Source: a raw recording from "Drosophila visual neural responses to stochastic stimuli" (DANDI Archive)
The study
The authors image neurons of the motion-detection circuit in the optic lobe of living fruit flies during visual stimulation, and alter ion channel expression in single cell types to ask how the timing of excitatory and inhibitory inputs affects the speed tuning of motion detection. Mi1 is one of the excitatory medulla inputs to the direction-selective T4 cells, which respond to moving light edges.

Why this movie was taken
It is one of many recordings, collected to measure the visual responses of individual cell types with and without channel manipulations. This is a control female with no manipulation listed (Mi1_GC6f). Mi1 neurons express GCaMP6f (brighter when calcium rises), imaged by two-photon microscopy with 930 nm excitation. One greyscale fluorescence panel; 195 frames, each the average of 4 raw frames, about 0.31 s apart, from 0 to 59.69 s. Times assume the stated 13 Hz rate (the series header says 3 Hz, taken to be an error). It is an excerpt from mid-session; the stimulus shown and its timing are not stored, and averaging blurs fast changes. Stripes or uniform background flicker are probably stray stimulus light. Frames appear already motion-corrected, so black margins and jumps can occur; bleaching is uncorrected. Contrast is fixed, with 1 px smoothing. No scale; orientation may be rotated or mirrored.

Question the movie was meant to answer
Does Mi1 calcium fluorescence change over time during a visual stimulation session in a control fly, and if so where and how fast?

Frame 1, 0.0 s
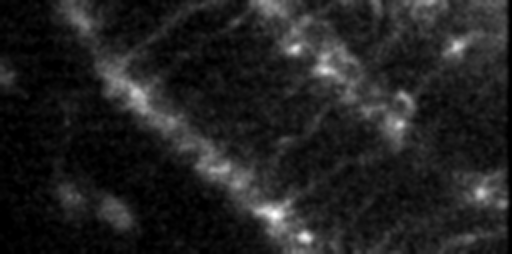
Mi1 neurons repeat once per column across the fly's medulla, so neighbouring cells report neighbouring points in visual space. Each is known to send a neurite inward from a cell body in the outer cortex, branching in layers M1, M5 and M9/10. Here the dim round bodies outside the continuous band are probably somata. That would make the band M1, the parallel row of lumpy arbors M5, and the isolated bright arbors farther in M9/10, with thin neurites crossing between layers.

In other work, light increments relieve Mi1 of glutamatergic inhibition from the lamina neuron L1. Mi1 then depolarizes, calcium enters, and its terminals release acetylcholine onto T4 dendrites in M10. T4 combines this fast excitation with differently timed inputs from neighbouring columns to compute direction. This control recording tests where and how fast Mi1 calcium follows the stimulus when its channels are unaltered.

For now, GCaMP6f is detectable in all the presumed layers, strongest in compact varicosities and faint in the connecting neurites and presumed somata. That may reflect more membrane, indicator and calcium in synaptic arbors. One frame cannot separate resting calcium from an ongoing response, or from differences in expression and focal depth, so this is only a reference state.

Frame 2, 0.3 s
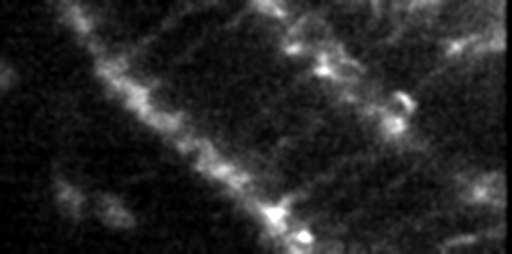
Mi1 arbors probably take up calcium within about 0.3 s, and one cell at the end of M1 does so through all its layers at once. In that column GCaMP6f rises by about half in the end M1 varicosity and in the M5 ring, and roughly doubles in a deep branch beside an M9/10 arbor. A thin neurite joins the end of M1 to the M5 ring, so depolarization of a single Mi1 cell, opening calcium channels from M1 to its output terminals, explains the pattern well.

Neighbouring M1 columns and the adjacent M5 arbors gain less, about a fifth to two fifths, as expected if columns see different light. The bright M9/10 arbor next to that deep branch does not change, so it probably belongs to another Mi1 cell.

One presumed soma of the outer pair brightens modestly while its neighbour stays constant; a soma has little membrane for its volume, so its calcium should move less and later. A tiny focus shift cannot be ruled out from one step, but it would have to favour the arbors of one column.

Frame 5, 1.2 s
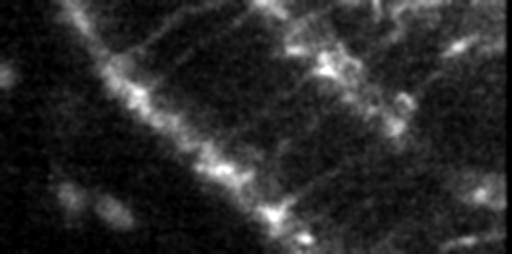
Neighbouring Mi1 columns move in opposite directions over this second: the cell at the end of M1 clears calcium while the columns farther along the band keep gaining it. GCaMP6f falls by about a fifth in the end M1 varicosity, the M5 ring and the deep branch beside the M9/10 arbor, together and in all three layers. That is what one Mi1 cell repolarizing would produce, with calcium pumped out faster than it enters.

Meanwhile the mid-band varicosity rises by about a third and the adjacent M5 arbors by about a fifth, so M1 and M5 of the other columns rise together. Each Mi1 samples its own point in space, so staggered excitation of this kind could come from a patterned or moving stimulus.

The soma farther along the cortex brightens by about half over the same second, and the fainter soma of the outer pair also stays raised. Calcium probably spreads into, or enters, some cell bodies too, though a slight focus change could add to this.

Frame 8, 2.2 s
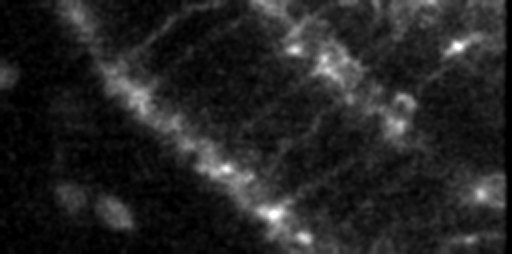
Mi1 cells across most columns lower their calcium over this second. GCaMP6f falls by about a quarter to a third along M1 from 1.2 to 2.2 s, and the matching M5 arbors fall by a similar amount, with outlines unchanged. A loss shared by the layers and by many columns fits calcium being pumped out and buffered as excitation wanes. In other work, Mi1 calcium after a light increment peaks and relaxes to a plateau within 2 s even while the light stays on (PMC6845231), so the stimulus need not have darkened.

The two somata that had brightened fall by about a third as well, while the other soma of the outer pair stays constant. The response therefore reaches some cell bodies.

The fall is uneven. The compact M1 varicosity toward the band's end loses only about a tenth, and one presumed M9/10 arbor does not fall with M1, so columns differ in timing or size of response.

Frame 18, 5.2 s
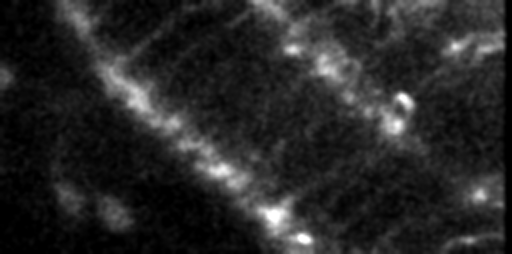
Mi1 cells go through a shared calcium trough and recovery, then one cell fires off a separate brief transient. GCaMP6f along M1 stays low from 2.5 to 3.7 s, then rises by about half between 3.7 and 4.3 s in several neighbouring columns and remains raised. Renewed calcium entry on depolarization, perhaps as L1 inhibition lifts in brighter light, fits a rise this fast. The M5 arbor farthest from the ring rises too, by about a fifth, and the adjacent one more slowly. The two responsive somata climb with M1.

At 5.2 s the end Mi1 cell brightens through its whole length in one step: its M1 varicosities, its M5 ring by about two thirds, and its deep branch about twofold, while the M9/10 arbor beside that branch and the large M5 varicosity do not change. A transient confined to one column and present in M1, M5 and M9/10 is better explained by calcium in one Mi1 cell than by tissue movement, which would not select a single cell.

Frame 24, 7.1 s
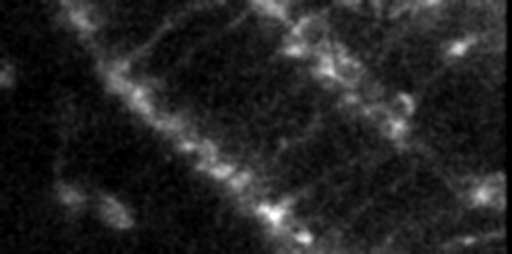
The end Mi1 cell clears most of its transient within about 0.3 to 0.6 s, whereas other columns hold raised calcium for another second. Its M5 ring and deep branch lose GCaMP6f together in the step after 5.2 s and are back near baseline by about 6.2 s. A one-step rise followed by a graded fall is the time course expected of a calcium transient reported by GCaMP6f, and it occurs in all layers of one cell.

Along M1, GCaMP6f stays high until about 6.2 s, then drops by a quarter by 7.1 s. The M5 arbors turn down slightly later, and the two responsive somata peak near 6.2 to 6.5 s before falling, so the cell bodies trail the arbors as diffusion and slow clearance would predict. Excitation is probably waning across these columns.

A thin neurite leaves the ring toward M9/10. It leads to the deep branch that flashed, while the bright arbor beside that branch stayed constant and is probably a neighbouring Mi1's terminal.

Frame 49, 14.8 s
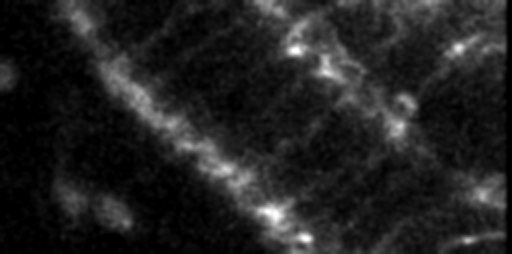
Mi1 columns along M1 settle to low calcium by about 10.5 to 13.5 s, then rise together. During the decline the end Mi1 cell alone produces a transient at 8.6 s: its end M1 varicosity and M5 ring gain by more than half and its deep branch doubles within one 0.3 s step, then decay over about 0.6 s. Far M1 columns, M5 arbors outside that column and the somata do not join in, so this is activity in one column and not a movement of the whole tissue.

The slow loss in M1 is harder to read. M1 and the two responsive somata fall together, the fainter outer soma by about half, while its neighbour stays constant. A sustained drop in excitation could do this, but a slow drift in depth could contribute.

From 13.8 to 14.5 s GCaMP6f rises by about half across M1, and by about a quarter in several M5 arbors, with the end cell flashing again at 14.5 s. The fainter outer soma climbs through 14.5 s and the soma farther along brightens by 14.8 s, behind M1. That order favours calcium entry over a focus change.

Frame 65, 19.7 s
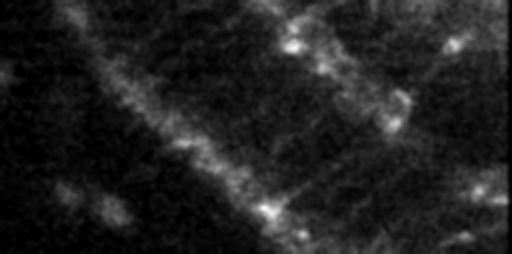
Mi1 columns dip briefly, then hold raised calcium for about 3 s before dropping together. GCaMP6f along M1 falls by 15.4 to 15.7 s, recovers by 16.3 s and stays high until about 19.1 s, then loses about a third by 19.7 s. Maintained excitation followed by its withdrawal would give this plateau and fairly quick fall. The mid-band varicosity behaves differently: it peaks at 16.9 s and is already low by 18 s, so columns do not share one input.

Most M5 arbors follow M1, rising to 17 to 19 s and falling by 19.7 s. The large M5 varicosity instead keeps climbing to about 18.8 s and remains bright at 19.7 s. The M1 segment that a thin neurite links to it does the same, so this is probably one Mi1 cell with sustained calcium and not a difference between layers.

The fainter outer soma rises with M1, peaks near 17.2 s and falls with it, while its neighbour stays within about 10 to 15% of its mean. Calcium reaching that cell body fits better than a moving plane, which should disturb both.

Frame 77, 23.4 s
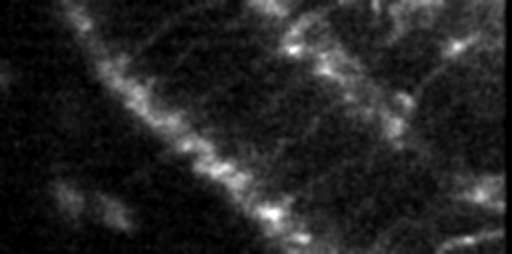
Mi1 columns in M1 stay at low calcium for about 3 s, then take up calcium together. GCaMP6f is weakest near 20.0 to 20.3 s and fluctuates modestly until 23.1 s, apart from one rise in the mid-band varicosity at 21.2 s. By 23.4 s, a single 0.3 s step, it has risen by about a quarter to more than a half across many neighbouring columns. Many columns depolarizing at once, as a widespread light increment could cause, fits a step this sharp.

M5 begins to share the rise: the adjacent arbor gains about a quarter and the ring a fifth, while the arbor farthest from the ring has hardly changed yet. The large M5 varicosity stayed bright through the M1 trough and lost a little just before the step, so its Mi1 cell keeps its own slower course.

The fainter soma of the outer pair brightens by nearly half with M1, but its neighbour and the soma farther along do not. This selective change suggests calcium in one cell body, although a small focus contribution cannot be excluded.

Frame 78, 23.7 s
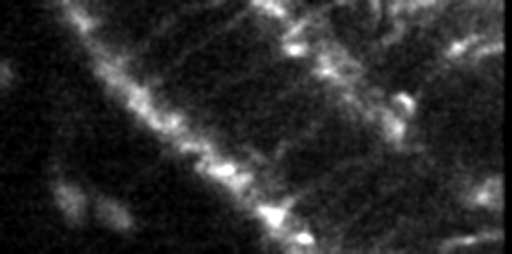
Mi1 cells throughout the field reach a strong shared calcium peak. In one further 0.3 s step GCaMP6f rises by about a third to more than a half along the whole of M1, and the M5 arbor farthest from the ring gains about 80%. Adjacent and large M5 arbors gain less, about a fifth each. This is the widest response so far, and M1 and M5 of the same columns rise together, as expected when the whole Mi1 cell depolarizes.

The end cell takes part fully: its end M1 varicosity and M5 ring each gain about half and its deep branch doubles. The triangular side of the end varicosity is the start of the neurite running to that ring.

The presumed somata respond too. The fainter one of the outer pair and the one farther along brighten strongly, whereas the other member of the pair gains only slightly. No structure loses signal while these gain it, which a shift of the focal plane would be expected to cause. A widespread light increment is a plausible trigger, but its timing is unknown.

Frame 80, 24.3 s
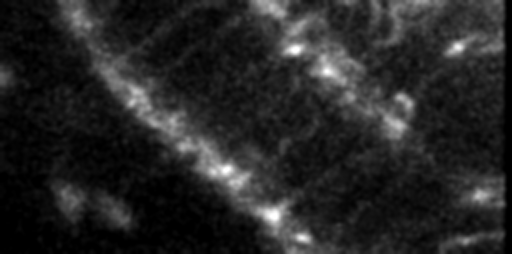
Mi1 cells begin clearing calcium from the shared peak. GCaMP6f falls by about a fifth along M1 between 23.7 and 24.3 s, and in the farthest M5 arbor by a similar amount. A shared fall over about 0.6 s is within the range of GCaMP6f decay, so calcium entry has probably weakened as the cells repolarize or adapt.

The end cell clears fastest: its M5 ring, end M1 varicosity and deep branch lose about a quarter to a third together. The adjacent M5 arbor holds its gain, so columns differ in how long excitation lasts.

The responsive somata are slower. The fainter outer soma and the one farther along are brightest at 24.0 s, one step after the arbors, and fall by 24.3 s. Calcium reaching a large cell body after the fine processes would give this lag, and a focus change would not.

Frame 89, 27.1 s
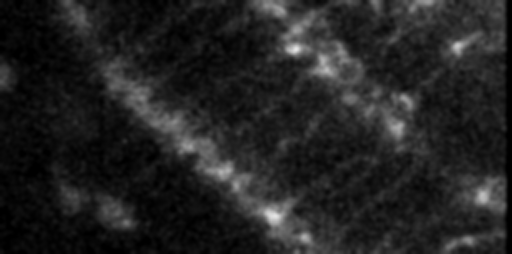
Mi1 columns let calcium fall slowly over almost 3 s, in steps and not in one decay. After the fast loss from the 23.7 s peak, GCaMP6f along M1 stays moderately raised to about 25.8 s, then declines to a low by 27.1 s. In other work Mi1 calcium relaxes from an ON peak to a maintained plateau (PMC6845231), so a fast fall followed by a slower one is plausible for weakening excitation.

Smaller events ride on it. At 24.9 s the end cell's M1 varicosity, M5 ring and deep branch brighten together and fade within about 0.3 to 0.6 s, and the mid-band varicosity rises then and again at 25.8 s. These are probably brief depolarizations of single columns.

M5 follows the decline: its arbors fall by about a fifth to a quarter by 27.1 s. The fainter outer soma also loses about a third from 25.8 s while its neighbour changes little, tracking M1. A slow drift in depth could add to the longer trend.

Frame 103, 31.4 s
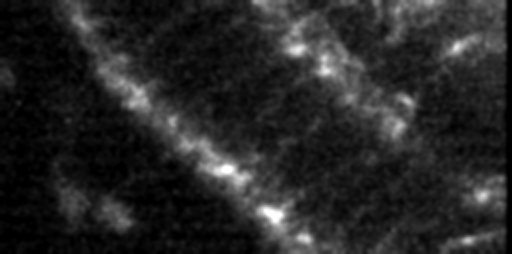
Mi1 columns along M1 stay at low calcium until 31.1 s, then rise sharply together by 31.4 s. GCaMP6f gains about two thirds in the central M1 columns and about half in the mid-band varicosity within that 0.3 s step. Calcium entry as many columns depolarize fits this speed. M5 joins in part: the farthest arbor gains about a quarter and the adjacent one slightly, while the large varicosity stays flat.

The fainter soma of the outer pair rises with M1, from very dim at 28.3 to 31.1 s, while its neighbour stays constant. The soma farther along has not risen yet, as expected if cell bodies trail the arbors.

During the quiet period the end Mi1 cell has a transient of its own at 28.9 s. Its M1 varicosity and M5 ring gain by half or more and its deep branch doubles in one step, then fade by about 29.5 s, while M1 elsewhere and the somata do not follow. A stimulus passing that column's point in space could excite it alone.

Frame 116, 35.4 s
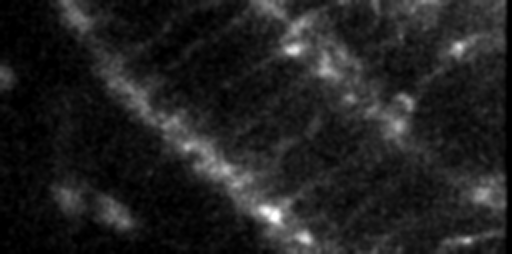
Mi1 cells reach a shared calcium peak at 32.0 s and then clear it. GCaMP6f spreads into columns that were dimmer at 31.4 s, reaches about twice its 31.1 s level in most of M1, and is low again by 33.5 s. The M5 arbors follow, the farthest one strongly and the adjacent one weakly, so the response runs through both layers. A fall over about 1.5 s fits clearance as excitation wanes.

The end cell joins at 32.0 s in its M1 varicosities, M5 ring and deep branch, and its neurite toward the ring stands out as it brightens.

The fainter outer soma and the one farther along peak at 32.3 s, one step after the arbors, while the remaining soma hardly changes. This lag supports calcium and is hard to obtain from a moving plane.

A smaller second rise follows: the mid-band varicosity at 34.2 s, then the far M1 columns and both responsive somata at 34.5 to 34.8 s. That order suggests columns excited in turn, and M1 is low again by 35.4 s.

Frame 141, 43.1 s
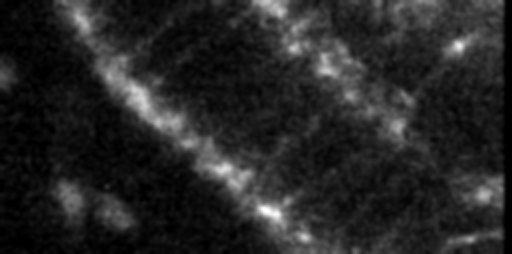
Mi1 columns along M1 stay at low calcium for most of 7 s, lowest near 39.4 to 40.3 s, then take up calcium together. The rise begins at 42.8 s and is mostly a single 0.3 s step: by 43.1 s GCaMP6f has roughly doubled in the central M1 columns and increased by about half in the mid-band varicosity. The farthest M5 arbor gains about two thirds and the adjacent one about a third, so M5 shares the response in those columns. Many columns depolarizing to a widespread light increment would explain it.

The end Mi1 cell does not take part. Its M5 ring and deep branch, which sank slowly to their lowest level near 40 s, stay low at 43.1 s, and its end varicosity gains little. A column outside the stimulus, or one held inhibited, could stay silent while its neighbours respond.

The fainter outer soma doubles, and becomes the brighter of the pair because its neighbour stays constant. This points to calcium in one cell body.

During the quiet period only small, single-column rises appear, such as the mid-band varicosity at 36.0 and 37.2 s.

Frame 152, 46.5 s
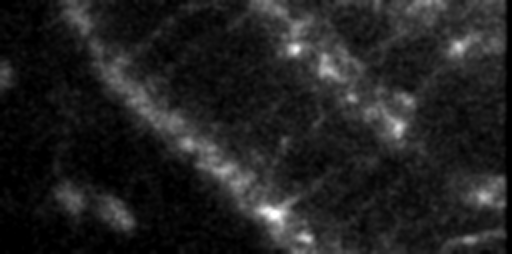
Mi1 columns lose calcium in stages after the shared rise. GCaMP6f in the central M1 columns drops by about a quarter between 43.1 and 43.7 s, whereas the mid-band varicosity only peaks at 43.7 s and then falls through 45.2 s. Columns therefore turn on and off about 0.6 s apart, which a stimulus crossing the retinotopic map could produce. The matching M5 arbors fall with M1: the farthest one loses over a third by 46.5 s.

The end Mi1 cell, silent at 43.1 s, responds on its own schedule at 44.6 s. Its end M1 varicosity gains about half, and its M5 ring and deep branch brighten in the same step and stay high through 44.9 s. Some far M1 columns also gain at 44.6 s, so the input was wider than one column.

The fainter outer soma stays raised until about 45.5 s and then declines, outlasting M1, while its neighbour is nearly constant. Slower clearance from a large cell body would give that. The large M5 varicosity gains modestly by 45.2 s, again following its own course.

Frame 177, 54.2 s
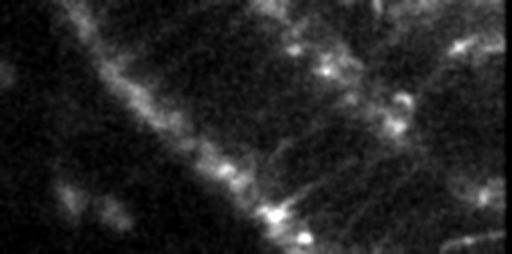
Mi1 columns go through a small calcium rise, a trough, and then a larger staggered rise. The mid-band varicosity flickers at 48.0 s; at 48.9 to 49.2 s it and the central M1 columns gain about a fifth to a half over 47.7 s, and the M5 arbors tied to them gain too. The far end of M1 does not rise until 49.8 s. The fainter outer soma stays dim at 48.9 s and brightens at 49.8 s with those far columns, which it has tracked before, so it probably belongs to a Mi1 cell there. The end cell flickers at 49.5 s. These are probably brief excitations of separate columns.

M1 reaches its low at 51.4 to 52.6 s. Far and central columns then regain GCaMP6f from 52.9 s, the end cell's M1 varicosity, M5 ring and deep branch rise from 53.2 s and stay high to 54.2 s, and the mid-band varicosity gains mainly by 54.2 s. The outer soma more than doubles by 54.2 s while its neighbour stays constant. Excitation reaching columns at different times fits this order, and M5 rises with M1.

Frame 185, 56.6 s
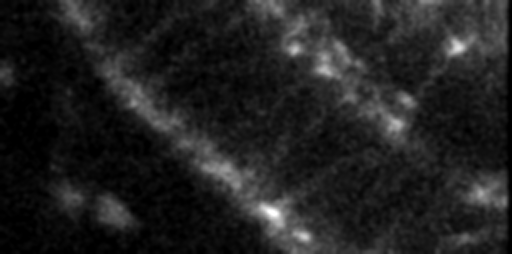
Mi1 columns first complete their calcium rise and then lose it together. GCaMP6f peaks along M1 at about 54.5 to 55.1 s, with the mid-band varicosity brightest at 54.8 s, stays fairly high to 55.4 s and falls by about a quarter to a third by 56.3 s. A shared loss over about 1 s fits clearance as excitation wanes.

M5 follows: the farthest and adjacent arbors peak near 54.8 s and fall by about a fifth by 56.6 s. The large M5 varicosity rises and falls only slightly. The end cell's M1 varicosity, M5 ring and deep branch stay raised until about 56.0 s and then drop together, so that column was excited for some 3 s instead of in one brief flash.

The fainter outer soma peaks at 55.1 s and the one farther along at 55.4 s, after the arbors, and both fall with M1, while the remaining soma changes little. This order again points to calcium reaching cell bodies late. Clear thin neurites during the fall show that the signal is not lost everywhere.

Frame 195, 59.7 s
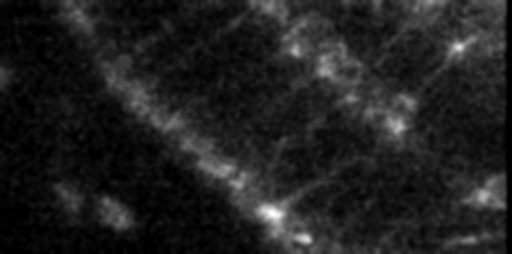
Mi1 columns along M1 end the recording at low calcium, after several local transients. The end Mi1 cell rises at 57.2 s and peaks at 57.5 s: GCaMP6f in its M1 varicosity and M5 ring gains about half over 56.9 s and its deep branch nearly doubles, then all fall within about 0.6 s. The rest of M1 stays low, so this is a single-column response. The fainter outer soma brightens briefly at 57.2 s, before that peak, and probably reports a different cell.

The bright M9/10 arbor beside that deep branch has its own rise, holding about a quarter above its usual level from 57.8 to 58.5 s. It does not share the end cell's time course, which supports its belonging to another Mi1. The mid-band varicosity flashes alone at 58.2 s.

A thin neurite continues from the end varicosity toward M5, so its triangular "side branch" is the start of the neurite linking these layers. By 59.7 s M1 is dim, with clear thin neurites. Single columns thus stay active while the population is quiet, as expected of cells that each watch one point in space.

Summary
Mi1 neurons repeat once per medulla column and carry light-increment signals inward to T4. In other work Mi1 calcium rises to light ON; this needs release from glutamatergic inhibition by L1, and GABAergic inhibition also contributes (PMC6845231). Here GCaMP6f is strongest in the presumed M1, M5 and M9/10 arbors and weaker in somata and thin neurites.

Many columns rose and fell together. They were low near 2.5-3.7, 10.5-13.5, 20-23, 27-31, 39.5-42.5, 51.4-52.6 and 59.7 s. Shared rises began near 0.3, 4.3, 14.2, 23.4, 31.4, 42.8 and 52.9 s, with smaller ones at 16.3 and 48.9 s. M5 arbors followed the M1 columns they belong to. The exception, the large M5 varicosity, followed its own M1 segment on a slower course, staying high from about 15 to 27 s and declining later.

One Mi1 cell at the end of M1 can be traced from its M1 varicosities along a thin neurite to the M5 ring and a deep branch. It flashed as a unit at 0.3, 5.2, 8.6, 14.5, 23.7, 28.9, 32.0, 44.6, 53.5 and 57.5 s, at 5.2, 8.6, 28.9 and 57.5 s with little or no new rise elsewhere, and it stayed silent in the shared rise at 43.1 s.

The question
Yes. Mi1 fluorescence changes repeatedly, in M1, M5 and M9/10 and in some somata, and calcium is the most likely cause. Shared rises take about 0.3-0.6 s and roughly double the signal in the strongest columns; they fall over about 1-3 s. The end cell rises within about one 0.3 s step, and in its isolated flashes has lost about half of the gain one step later and about four fifths after 0.6 s, close to the indicator's own speed.

Three features argue against focus as the main cause. Flashes follow the outline of one cell through three layers while adjacent structures stay flat. Large rises come without matching losses elsewhere. Two presumed somata often peak one step after the arbors, while a third soma, beside one of them, varies by only about 8%. Another control fly likewise shows M1 and M5 rising together. Slow drift in depth and bleaching may still shape the longer trends, there is no calcium-insensitive marker, and no change can be tied to a stimulus. Averaging over 0.31 s hides faster kinetics.

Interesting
1. A single Mi1 cell responds alone at some times and is silent during a population rise at 43.1 s. Column-sized receptive fields and a patterned stimulus would explain this. I am fairly confident of the single-cell activity, less so of the cause. Mapping each column's receptive field would test it.

2. Columns sometimes change in sequence: central M1 columns gain at 42.8-43.1 s while the mid-band varicosity peaks at 43.7 s and the end cell at 44.6 s; far and central columns lead again at 52.9 s. A stimulus crossing the retinotopic map could do this. Confidence is low; moving an edge in opposite directions should reverse the order.

3. The Mi1 cell with the large M5 varicosity shows mostly slow changes beside fast neighbours. It may receive sustained input or handle calcium differently, but slow drift in depth could mimic this. Imaging the same cell in volume with a calcium-insensitive red marker would separate these.

